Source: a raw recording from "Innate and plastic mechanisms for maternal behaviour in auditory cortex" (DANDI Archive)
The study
The authors image calcium in excitatory or inhibitory neurons of the auditory cortex of female mice while playing pure tones, pup distress calls, and calls morphed to be faster or slower. They ask how much of the cortex's sensitivity to pup calls is innate, and how pup experience and oxytocin shape it.

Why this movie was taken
It is one of many recordings made to compare responses across animals, sounds and stages of co-housing. Mouse NV32 (C57BL/6), a virgin female, was imaged at baseline, before co-housing with a mother and litter. Two-photon imaging, in vivo, of a calcium indicator (type not recorded) in excitatory neurons; a cell brightens as calcium rises with firing. Prototypical calls (most common interval between syllables) and non-prototypical calls were played; the session label suggests j8a (prototypical), j1a and j3a (non-prototypical). Sound times are not stored, so no change can be tied to a call. One grey panel; scale not recorded. 232 frames, about 0.26 s apart, 0 to 59.14 s of clip time, cut from raw frames 376-609 of 1220. Running mean of 3 frames (0.8 s), light smoothing, fixed contrast, gamma 0.7, enlarged 1.5-fold; no motion or bleaching correction. The view may be rotated or mirrored.

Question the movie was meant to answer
Does calcium signal change in individual excitatory neurons while pup calls are played, and if so in which cells, when, and how alike are the changes across cells?

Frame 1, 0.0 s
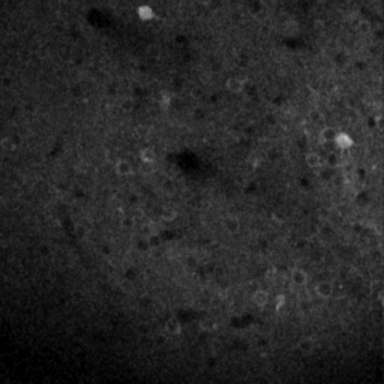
Excitatory neurons of a virgin female's auditory cortex are mostly quiet at this moment, in a network that turns sound into sparse firing. Input from the auditory thalamus and neighbouring cortical cells depolarises these neurons. Each spike opens voltage-gated calcium channels, and the indicator brightens within a fraction of a second, then fades over roughly a second or more as calcium is pumped out. Local inhibitory neurons normally limit which cells fire and for how long. The experiment asks which neurons respond to pup calls of typical or altered rhythm before the mouse has lived with pups.

Many cell bodies appear as dim rings, because the indicator fills the thin cytoplasm and is largely kept out of the nucleus. The diffuse glow between them comes from the neuropil, the mesh of dendrites and axons. Small dark spots are probably unlabelled cells or small vessels in cross-section, and the larger dark patches are probably blood vessels.

Two cells stand out, filled across the nucleus, one with fine processes leaving its soma. They could be firing, but a filled nucleus also suggests heavy indicator expression or poor health, in which case they should stay bright. One frame cannot separate these, so the dim rings serve as the baseline for later changes.

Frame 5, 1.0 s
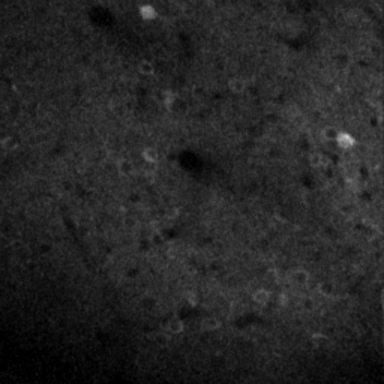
The brain tissue probably moved slightly through the imaging plane during this second, so most of the change here is not firing. Several neurons fade while others appear: a ring-shaped soma below the filled cell near the large vessel shows up by 0.8 s, and a short curved process appears beyond the lower group of cells. At the same time, rings next to the central vessel and in the lower group become faint or incomplete. The vessel's dark outline also changes shape and the whole field slides a little, which calcium in neurons cannot explain but a shift in depth can. Breathing or body movement is the likely cause.

The newly visible soma could still be a cell whose calcium rose, but its timing with the shift makes that weak evidence. The two filled cells stay bright throughout, which slightly favours heavy indicator expression or poor health over a brief burst of spikes, though one second is short. No neuron shows a clear calcium transient yet.

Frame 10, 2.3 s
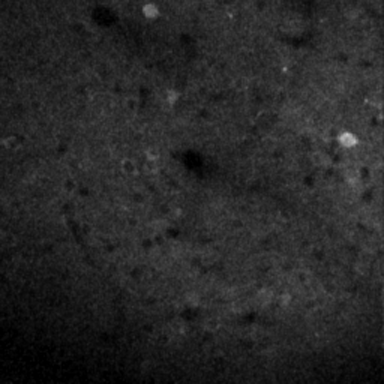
The tissue probably kept shifting through the imaging plane, so the plane now cuts a slightly different layer of cells rather than showing neurons falling silent. From about 1.3 to 2.3 s, ring-shaped somata in the lower group, beside the right-hand filled cell and below the filled cell near the large vessel fade together, and the curved process disappears. Calcium decay would dim the rings, but many cells fading with loss of their dark nuclei, while vessels and filled cells slide the same way, fits movement better. The soma that appeared by 0.8 s is gone too, weakening the case for a calcium rise there.

A ring left of the central vessel sharpens, and another in the upper field clears by 2.0 s then vanishes, as other depths come into focus. Small bright points appear at 2.3 s as the neuropil around them begins to brighten across the field. They are probably neurites, and the shared rise hints at activity rather than depth alone, but this is only its start. Both filled cells remain bright, probably because their somata still span the plane. No soma shows a clear calcium transient.

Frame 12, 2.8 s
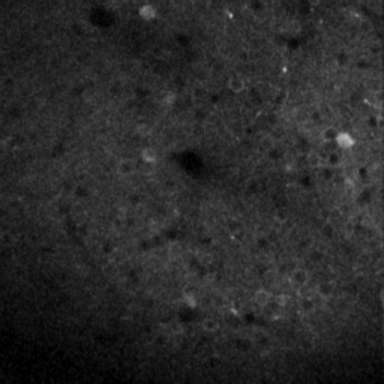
The network probably becomes briefly active together while the tissue slides back toward its starting position. The neuropil brightens across almost the whole field, reaching about 14% above its level at 1.0 s, which suggests calcium rising in many dendrites and axons at once; in visual cortex such signals sum the activity of many processes (PMC5519560). Scattered bright points in the upper field, near the right edge and in the lower group flare with it, probably neurites or boutons. A change of depth would be expected to brighten some places and dim others rather than raise nearly all of the neuropil, though it may contribute.

Two somata join in, one just left of the central vessel and one just above the lower dark vessel, both brighter than at 2.3 s. Movement still affects the rings: those in the lower group and upper field regain rims and dark nuclei between 2.6 and 2.8 s, which supports the reading that they had gone out of focus rather than silent. Neither filled cell shows a rise. A sound or the movement itself could have recruited the network, but neither can be tested here.

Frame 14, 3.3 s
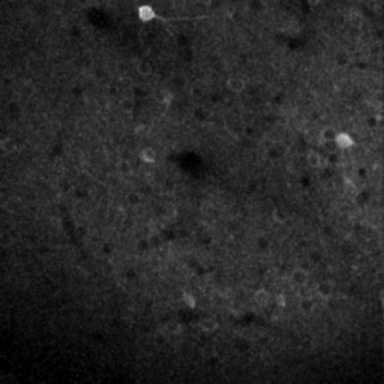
The filled neuron near the large vessel probably begins a burst of spikes. Its soma more than doubles in brightness between 2.8 and 3.3 s, and a long thin neurite, barely visible at 3.1 s, now extends from it, as expected if calcium enters soma and neurite together. At 3.3 s its rim is bright around a dimmer centre, so the cytoplasm may lead the nucleus. The tissue had been moving until about 3 s, so some refocusing is possible, but the soma keeps its outline and was much dimmer when the field lay in nearly this position at the start. The right-hand filled cell does not brighten with it.

The shared activity at 2.8 s is meanwhile fading. The neuropil falls back toward its earlier level, and the bright points in the upper field and the short process above the right-hand filled cell disappear with it. The soma left of the central vessel peaks near 3.1 s as a bright ring around a dark nucleus, supporting a calcium rise there, though its profile changed as the tissue settled.

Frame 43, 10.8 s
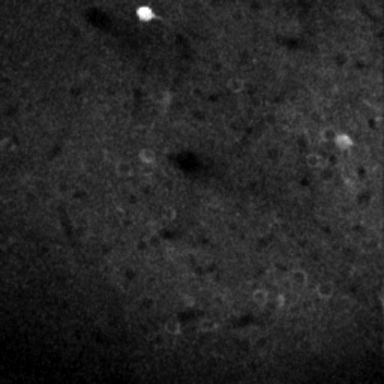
The filled neuron near the large vessel fires in at least two bursts, and a second neuron at the right edge gives a clear calcium transient of its own. The filled soma peaks near 4.7 s, falls to roughly half by 7 s, peaks again near 8.4 s and then fades gradually to 10.8 s. Its long neurite lengthens with each peak and is lost as the soma dims. The tissue stays within about a tenth of a soma's width for most of this time, and neighbouring rings keep their outlines, so calcium entry and clearance explain these cycles better than depth.

The right-edge neuron, above the right-hand filled cell, is barely visible at 7.2 s, becomes a bright rim around a dark nucleus with a thin neurite by 7.9 to 8.2 s, is faint by 9.5 s and gone by 10.8 s. Spikes would raise calcium in both compartments, and it fades while the field is still, which argues strongly against refocusing. Its peak falls close to the filled cell's second burst, perhaps by chance or through shared input. The right-hand filled cell and most rings do not follow.

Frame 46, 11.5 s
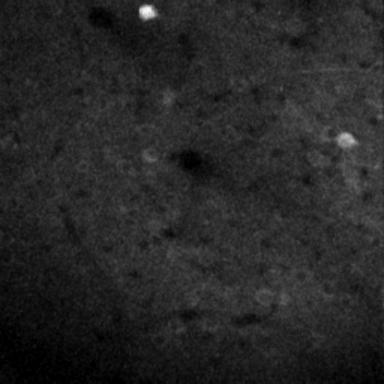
The tissue probably slid to a new depth again, so the plane now passes the edges of several neurons rather than their middles. Between 11.0 and 11.5 s, the ring-shaped somata in the upper field and at the far side of the lower group fade almost completely. A neuron just below and beside the right-hand filled cell turns from a ring with a dark nucleus into a faint disc, as expected if the plane grazes the cytoplasm capping its nucleus. Falling calcium would dim the rim but should not hide the nucleus this way, and vessels and filled cells shift together over the same interval.

A long, nearly straight neurite appears in the upper right field only at 11.5 s, probably a dendrite or axon entering the plane, though a calcium rise within it cannot be excluded. The filled cell near the large vessel loses its short process and its soma keeps dimming, continuing the fade that followed its last burst, so falling calcium probably contributes as well as depth. The right-edge transient near 8.2 s is not weakened by this, since the tissue was still while that cell rose and faded.

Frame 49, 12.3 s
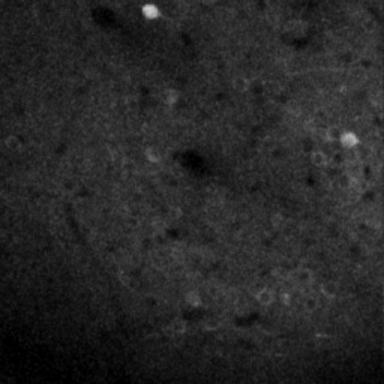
The tissue keeps sliding sideways, by about a quarter of a soma's width, yet probably returns in depth, so the plane again cuts many neurons through their middles. The neuron below and beside the right-hand filled cell, a faint disc at 11.5 s, regains a clear rim and dark nucleus by 12.0 s and keeps them at 12.3 s. A ring in the upper field and several in the lower group return over the same half-second, and one at the far left edge is clear by 12.3 s. This supports the earlier reading that the plane had grazed these cells, since a shared calcium rise would brighten their cytoplasm without uncovering their nuclei.

The long neurite in the upper right shows more of its length toward the centre by 12.0 s, then fades, while a short bright one appears below the lower group. Both probably cross the plane at a slant, though a local calcium rise cannot be excluded. The filled cell near the large vessel shows its thin process again while its soma dims further, so its calcium is probably still being cleared. The right-hand filled cell stays bright. No soma shows a new calcium transient.

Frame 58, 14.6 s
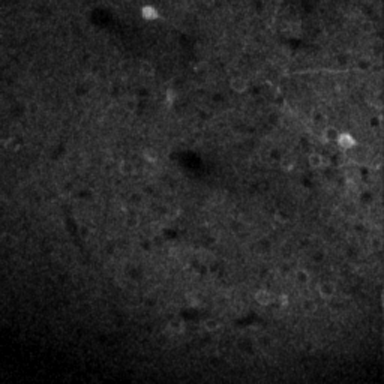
The tissue probably swings through another cycle of depth, and the plane ends at 14.6 s in a layer where several neurites lie nearly flat. The long neurite in the upper right is lost from about 12.8 to 13.8 s, then returns along the same path at 14.3 s, sharper than before. A slanting process running from the upper field toward the right-hand filled cell, and a thin one just below that cell, emerge with it. Dendrites can carry local calcium signals, but several separate processes appearing together as nearby nuclei sharpen fits refocusing better.

The ring-shaped neuron below and beside the filled cell fades by 13.8 s and regains its rim by 14.3 s, in step with the neurite. The upper-field ring behaves differently, clearest near 13.3 s, as expected if the tissue tilts or deforms unevenly. The filled cell near the large vessel has now lost more than half the brightness of its last peak, which fits slow calcium clearance and argues against heavy indicator expression alone. The right-hand filled cell stays bright, so heavy expression or poor health still suits it. No soma shows a new transient.

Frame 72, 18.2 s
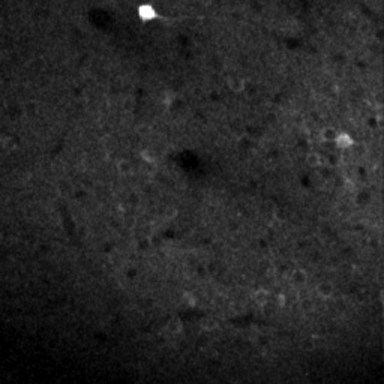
Two kinds of activity appear here: sustained firing in the filled neuron near the large vessel, and a brief calcium event spread through dendrites around the right-hand filled cell. The first soma climbs in steps from 14.8 s to more than twice its starting brightness by about 17.4 s and remains high at 18.2 s, while its neurite shows over a longer stretch. Repeated spikes could hold calcium up in both compartments, and its outline does not change as it brightens.

Around the right-hand filled cell, bright beaded segments beside and below its soma and farther above light up together from 16.6 s, roughly double by 16.9 to 17.2 s, and mostly fade by 17.7 s. Neighbouring rings keep their positions and outlines as the segments brighten, so a calcium event shared across a dendritic tree is likelier than refocusing, though a small shift follows at 17.4 s. The filled soma shows no rise, so either the dendrites belong to another neuron crossing the plane or this soma's indicator is too loaded to respond. The long upper-right neurite is nearly gone by 15.1 s.

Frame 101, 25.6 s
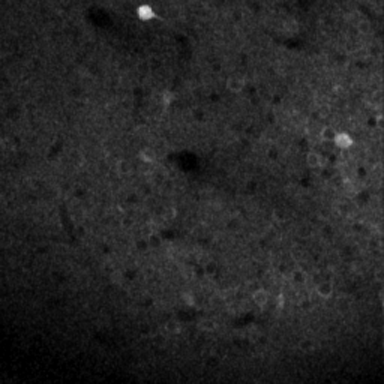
A neuron in the lower group, just above the dark vessel there, now probably fires, with calcium rising more than once. Its soma brightens to roughly one and a half times its level at 18.2 s by about 19.2 s, is back near its starting level by 20.7 s, and brightens again, less strongly, from about 21.8 to 24 s. Nearby rings keep much the same outlines and brightness. The soma's profile changes somewhat and a small slide occurs near 21.5 s, so the second rise is less certain than the first. The ring left of the central vessel is also a little brighter near 19.5 s, either from a weak rise of its own or from refocusing.

The filled neuron near the large vessel stays strongly raised for several seconds, dips near 22 s, recovers at 23 s, and then declines steadily to 25.6 s. Its neurite shortens and lengthens with the soma while the tissue around it barely moves. A train of bursts followed by clearance explains this better than depth. The right-hand filled cell stays level, so no rise is shared across the network.

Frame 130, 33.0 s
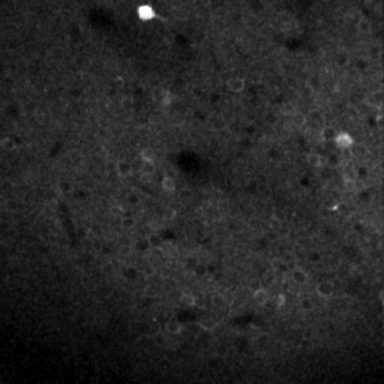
The filled neuron near the large vessel fires another strong, prolonged burst. Its soma keeps fading to about 29.2 s, then roughly triples within about a second by 30.2 s, with a long neurite and a faint process on its opposite side. By 33.0 s the long neurite has mostly gone and the soma has declined only modestly. The tissue is nearly still throughout and neighbouring rings keep their outlines, so calcium entry along the cell explains this much better than depth. The right-hand filled cell does not brighten with it.

The neuron just above the lower dark vessel brightens modestly again at 26.9 to 28.2 s and is almost lost by 30.5 s, with a partial rim back at 33.0 s. Another burst is probable, since the field does not move, though its changing profile leaves some doubt.

A soma just below and left of the central vessel changes from a dark nucleus with almost no rim at 31.0 s to a bright ring by 32.0 to 32.5 s and is still bright at 33.0 s, probably a calcium rise in a cell already in the plane. A bright point below the right-hand filled cell flares with it. No rise is shared across the network.

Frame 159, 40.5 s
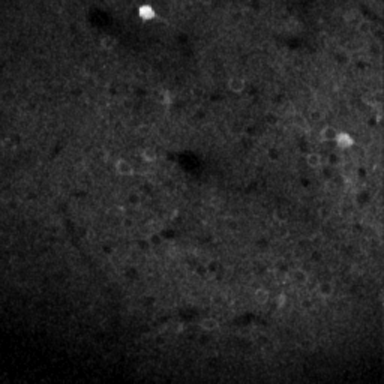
A neuron between the two dark vessels in the lower group gives a clear calcium transient, probably from two short bursts of spikes. Its soma is a dim ring at 34.3 and 35.6 s, nearly doubles by 36.9 s with a thin process extending from it, dips at 37.4 s, rises again at 37.9 s, and is back to a dim ring by 39.2 s. The ring keeps its dark nucleus before, during and after, the tissue is nearly still, and nearby rings show no matching rise. The process, brightest with the first peak and lost by 37.9 s, probably shared that first rise.

The soma below and left of the central vessel also behaves like a firing cell. It dims at 33.5 s, peaks again near 34.1 s and fades by 35.6 s, leaving a dark nucleus with almost no rim, as it looked before its rise. Its resting signal is simply too low to show a ring.

The filled cell near the large vessel stays high through further peaks near 35 and 38 s, its neurite lengthening with each, then fades steadily to 40.5 s as calcium is cleared. These cells peak at different times, so no rise is shared across the network, and no call can be linked.

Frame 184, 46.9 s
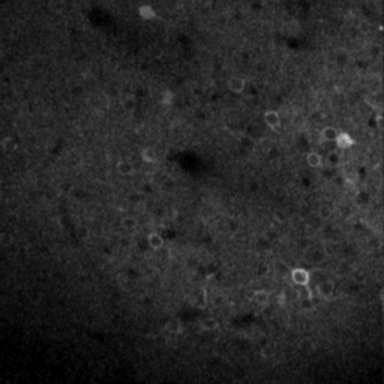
Several neurons begin to fire at nearly the same time by the end of this interval, the clearest shared somatic activity so far. A soma in the lower group stays a dim ring through 46.1 s, then brightens from 46.3 s around a dark nucleus, reaching roughly three times its resting level by 46.9 s as its dendrites become visible. Two more somata, one left of and above the right-hand filled cell and one in the lower left next to a small dark vessel, change from dark nuclei with barely visible rims to rings from the same moment. The tissue is almost still and their positions hold, so calcium entering with spikes explains this better than depth. Common input, perhaps a sound, could recruit such a scattered subset, but no call can be linked.

Earlier, another lower-group ring fires alone: it rises by nearly half at 43.8 s and is back to rest within about a second, its nucleus staying dark. Rings left of the central vessel brighten near 41 s, when the field slides slightly, so that change is less certain.

The filled cell near the large vessel dims steadily to its lowest level so far, most likely as calcium is cleared.

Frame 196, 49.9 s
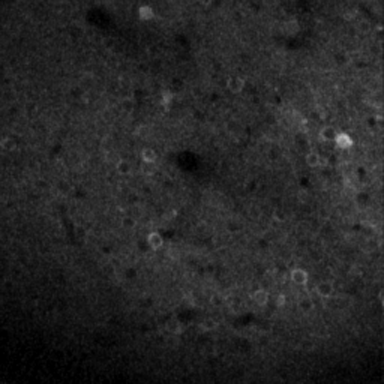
A scattered group of neurons completes a shared burst of calcium while the neuropil brightens across most of the field by nearly 10% at about 47.5 s, the mark of broader network activity. The lower-group soma peaks at 47.4 s and the lower-left soma at 47.6 to 47.9 s, each about four times its resting level. The ring right beside the first brightens near 47.9 s, and the ring below and beside the right-hand filled cell rises modestly near 47.4 s. The third soma noted at 46.9 s, left of and above that filled cell, fades by 48.4 s and leaves its dark nucleus in place, as falling calcium would. The tissue is almost still, so depth explains little of this.

In the two strongest cells the rim brightens most and the centre rises partly, so calcium probably reaches the nucleus too, or signal above and below blurs in.

Both fade toward rest by 48.9 s and then rise together again at 49.4 to 49.7 s to about two and a half times rest, a second, weaker burst in the same pair. This repeat favours common input over chance. A short neurite flares near the right-hand filled cell then. The filled cells show no matching transient.

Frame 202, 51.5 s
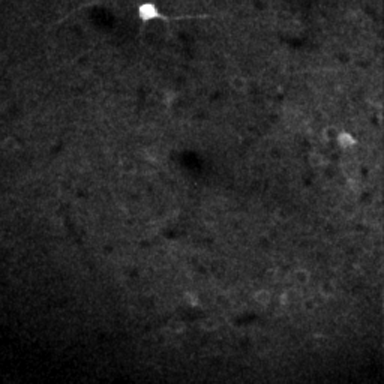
The filled neuron near the large vessel fires again after its long quiet period. Its soma is at its lowest until 50.4 s, begins to brighten by 50.7 s, jumps by 50.9 s and is about five times brighter by 51.5 s. A long process, two thinner branches curving away from the soma and a faint process beyond the vessel emerge with it, probably its dendrites and axon filling with calcium. The rise begins before the tissue starts to slide at about 51.2 s, and the soma keeps its outline, so a burst of spikes explains it better than refocusing. At 50.9 s its rim is briefly brighter than its centre, the reverse of its resting pattern, as expected if calcium enters the cytoplasm first and the nucleus follows a fraction of a second later.

The lower-left soma is back to rest by about 50.7 s, a dark nucleus with almost no rim, and the lower-group soma is again a dim ring, completing their second burst. From about 51.2 s the shift adds to this: nuclei soften and the rings left of the central vessel dissolve. The right-hand filled cell shows no matching rise.

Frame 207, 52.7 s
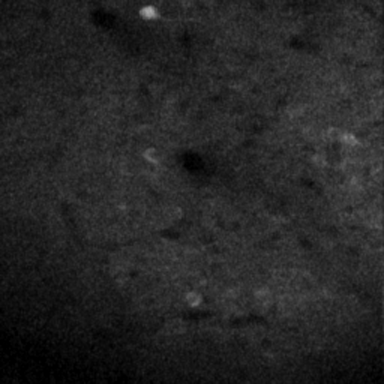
The tissue probably makes one of its larger shifts here, carrying the plane away from the middle of many neurons, and moves fast enough to smear them over the averaging time. The upper-right neurite is sharpest at 51.7 to 52.0 s and lost by 52.2 s, while rings in the upper field and lower group dissolve by 52.7 s and vessel outlines change. The right-hand filled cell blurs and fades too, which calcium alone would not do to the whole field. The filled neuron near the large vessel dims from about 52.0 s as its branches disappear, so calcium clearance after its burst and the shift probably act together.

Left of the central vessel, a soma appears as a bright crescent from 51.7 s and persists. The soma just above the lower dark vessel becomes a brighter, rounder patch, with a rim around a dimmer centre by 52.7 s. It had begun to brighten by about 50.7 s, before the shift, so renewed firing is possible, but partial refocusing on this side of a tilted plane could add to its change of shape. The lower-left soma that fired near 47 s stays at rest. No clear new transient begins.

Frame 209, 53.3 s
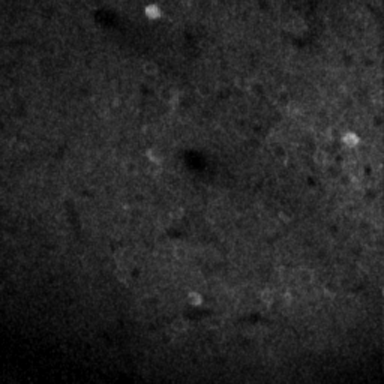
The tissue probably slows at its most displaced position, more than a third of a soma's width from where it lay before, and neurons on the right side come back into focus without clear evidence of firing. The right-hand filled neuron, smeared and faint at 52.7 s, is partly compact at 53.0 s and a bright round soma by 53.3 s. A calcium rise could add to this, but dark round profiles sharpen beside it, and rings return in the upper field and lower group over the same half-second. Some of the earlier loss was probably movement blurred by the 0.8 s averaging, rather than depth alone.

Left of the central vessel, the crescent-shaped soma shrinks to a short bright edge, which depth explains better than calcium clearance. The filled cell near the large vessel loses its thin process while its soma stays near the level it reached at 52.7 s, so either depth or the end of its burst could hide the process. The soma just above the lower dark vessel stays much brighter than nearby rings as its rim becomes a thick crescent. Its calcium may still be raised, but the changing profile leaves this uncertain.

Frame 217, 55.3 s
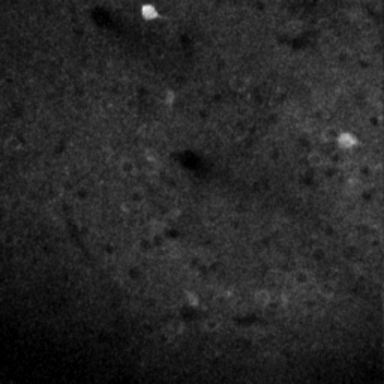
The tissue probably drifts gradually back, with smaller oscillations in depth on top, so cells leave focus at different times and few changes can be read as firing. A partly outlined soma between the central vessel and the right-hand filled cell is sharp at 53.5 s and dissolves by 54.3 s, while the upper-field ring lasts until about 54.0 s before fading. The ring below and beside the filled cell is clear at 53.5 s, weak at 54.0 s, clear again at 54.5 s and fainter after, too irregular for one burst and its clearance.

The filled neuron near the large vessel brightens from about 54.3 s to roughly one and a half times its level at 53.3 s, with a short process still visible at 55.3 s. Its earlier bursts in still tissue make new firing a reasonable explanation, but the field is moving here, so refocusing may share in it. The right-hand filled cell rises only slightly over the same time.

The soma just above the lower dark vessel ends as a diffuse, elongated patch without its rim, so its dimming cannot be read as falling calcium.

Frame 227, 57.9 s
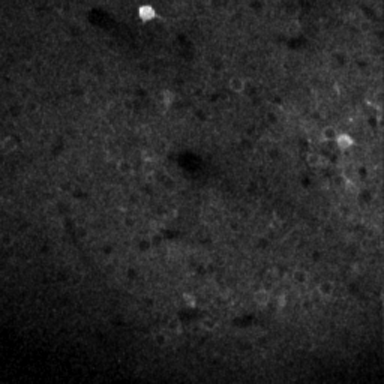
The dendrites around the right-hand filled cell probably carry a second tree-wide calcium event. Rings and dark nuclei beside this cell are already sharp by 55.8 s. A segment near the right edge starts to brighten by 56.1 s, and by 56.6 s a curved process below the soma, a beaded one past the neighbouring ring, a slanting neurite and brighter segments farther above have lit up together, roughly doubling. They fade from 57.1 s, leaving fragments by 57.9 s. These are the same segments that flashed near 17 s, in the same places and with a similar time course. The tissue hardly moves from 56.1 to 57.3 s and the rings keep their outlines, so calcium explains the flash better than depth.

The curved process seems to meet the filled soma, but the soma again shows no matching rise. The dendrites may belong to another neuron crossing here, or this soma's indicator may be saturated. In layer 5 of visual cortex, widespread tuft transients are usually coupled to the soma (PMC6974354), which makes an uncoupled soma less likely.

The upper-field ring is clearest near 57.1 s. The filled cell near the large vessel stays moderately bright, so firing may continue there.

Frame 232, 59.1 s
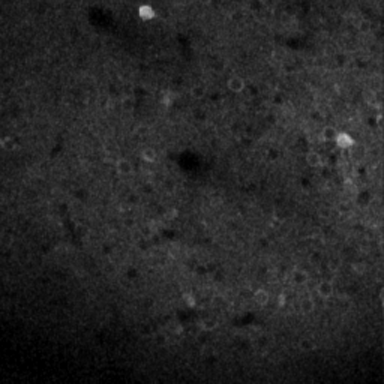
The tissue probably ends the clip with another small depth shift, without a clear new calcium transient. Left of the central vessel, two neighbouring neurons recover rims around dark nuclei from about 58.4 s, and both are distinct at 59.1 s. One has a brighter edge, but their shared return favours refocusing over firing. Meanwhile, the neurite fragments near the right edge fade by 58.6 s as a long neurite, probably the upper-right one seen earlier, emerges, is clearest at 58.6 to 58.9 s, then weakens. The upper-field ring becomes partial, then whole again. The right-hand filled soma stays level, while the one near the large vessel loses its short process and dims by about a third, probably as calcium is cleared.

Over the whole clip, a small set of neurons fired. The near-vessel filled neuron fired in long, repeated bursts. Other rings gave single or paired transients, and a scattered subset joined a network event near 47 s, with a mainly neuropil event near 2.8 s. Most somata show no convincing response, suggesting sparse activity, though the large shifts near 1 to 3, 11 to 15 and 51 to 56 s could hide weaker ones. No transient can be assigned to a call.

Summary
In auditory cortex, excitatory neurons combine thalamic and local input, while inhibition normally keeps their firing sparse; in awake rats, a sound typically drives less than 5% of neurons strongly at any instant (PMC2214813). Here most neurons stayed dim rings around dark nuclei.

A small set fired. The filled neuron near the large vessel was the most active: it brightened up to about fivefold, near 4.7, 8.4, 17 to 24, 30 to 38 and 51.5 s, its neurites lengthening with its soma, and faded over seconds between. Single neurons gave briefer transients at the right edge (about 8 s), above the lower dark vessel (19.2 s), below the central vessel (32 to 34.5 s), between the lower vessels (36.9 and 37.9 s) and in the lower group (43.8 s).

Two events were broader. The neuropil brightened across the field at about 2.8 s and again at 47.5 s. The second came with a lower-group and a lower-left soma, each rising about fourfold from 46.3 s, and weaker rises in at least three others. The two strong cells rose together again at 49.4 to 49.7 s. Dendrites around the right-hand filled cell flashed together near 17 and 56.8 s.

Tissue shifts near 1 to 3, 11 to 15 and 51 to 56 s explain many appearances and losses then. Between them the field was nearly still.

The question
Yes, calcium changed in individual neurons. It changed in a minority of cells, mostly at different times (8, 19, 32, 37 and 44 s), with most single peaks lasting about one to two seconds. The near-vessel filled cell differed, staying raised for up to several seconds. The most alike responses were the lower-group and lower-left somata, which began together at 46.3 s, peaked within half a second of each other and repeated at 49.5 s (compare 45.8, 47.4, 48.9 and 49.7 s). A neighbouring ring joined near 47.9 s, but most cells did not. Without sound times, no rise can be assigned to a call or its rhythm, and movement could hide weaker responses.

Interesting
1. The network event near 47 s recruited scattered somata and neuropil, and two cells repeated it together. Neuropil signals reflect many axons and dendrites (PMC5519560), so common input, perhaps a call, is plausible. Confidence is high for the event and low for its cause. Motion-corrected traces aligned to many calls would test it.

2. Two somata look filled across the nucleus but behave oppositely: one bursts strongly, with its rim leading its centre at 50.9 s, while the other stays level. Nuclear filling is linked to weaker responses in other work (PMC9699699), which suits only the level cell. Confidence is high for the difference and low for the cause. A calcium-insensitive reference label and later nuclear staining would help.

3. The dendritic segments flashed twice as one set without a rise in the soma they surround. They could belong to a deeper neuron, or that soma's indicator could be saturated. Confidence is fairly high for a shared calcium event and low for its owner. A depth stack tracing the branches to their soma would decide.

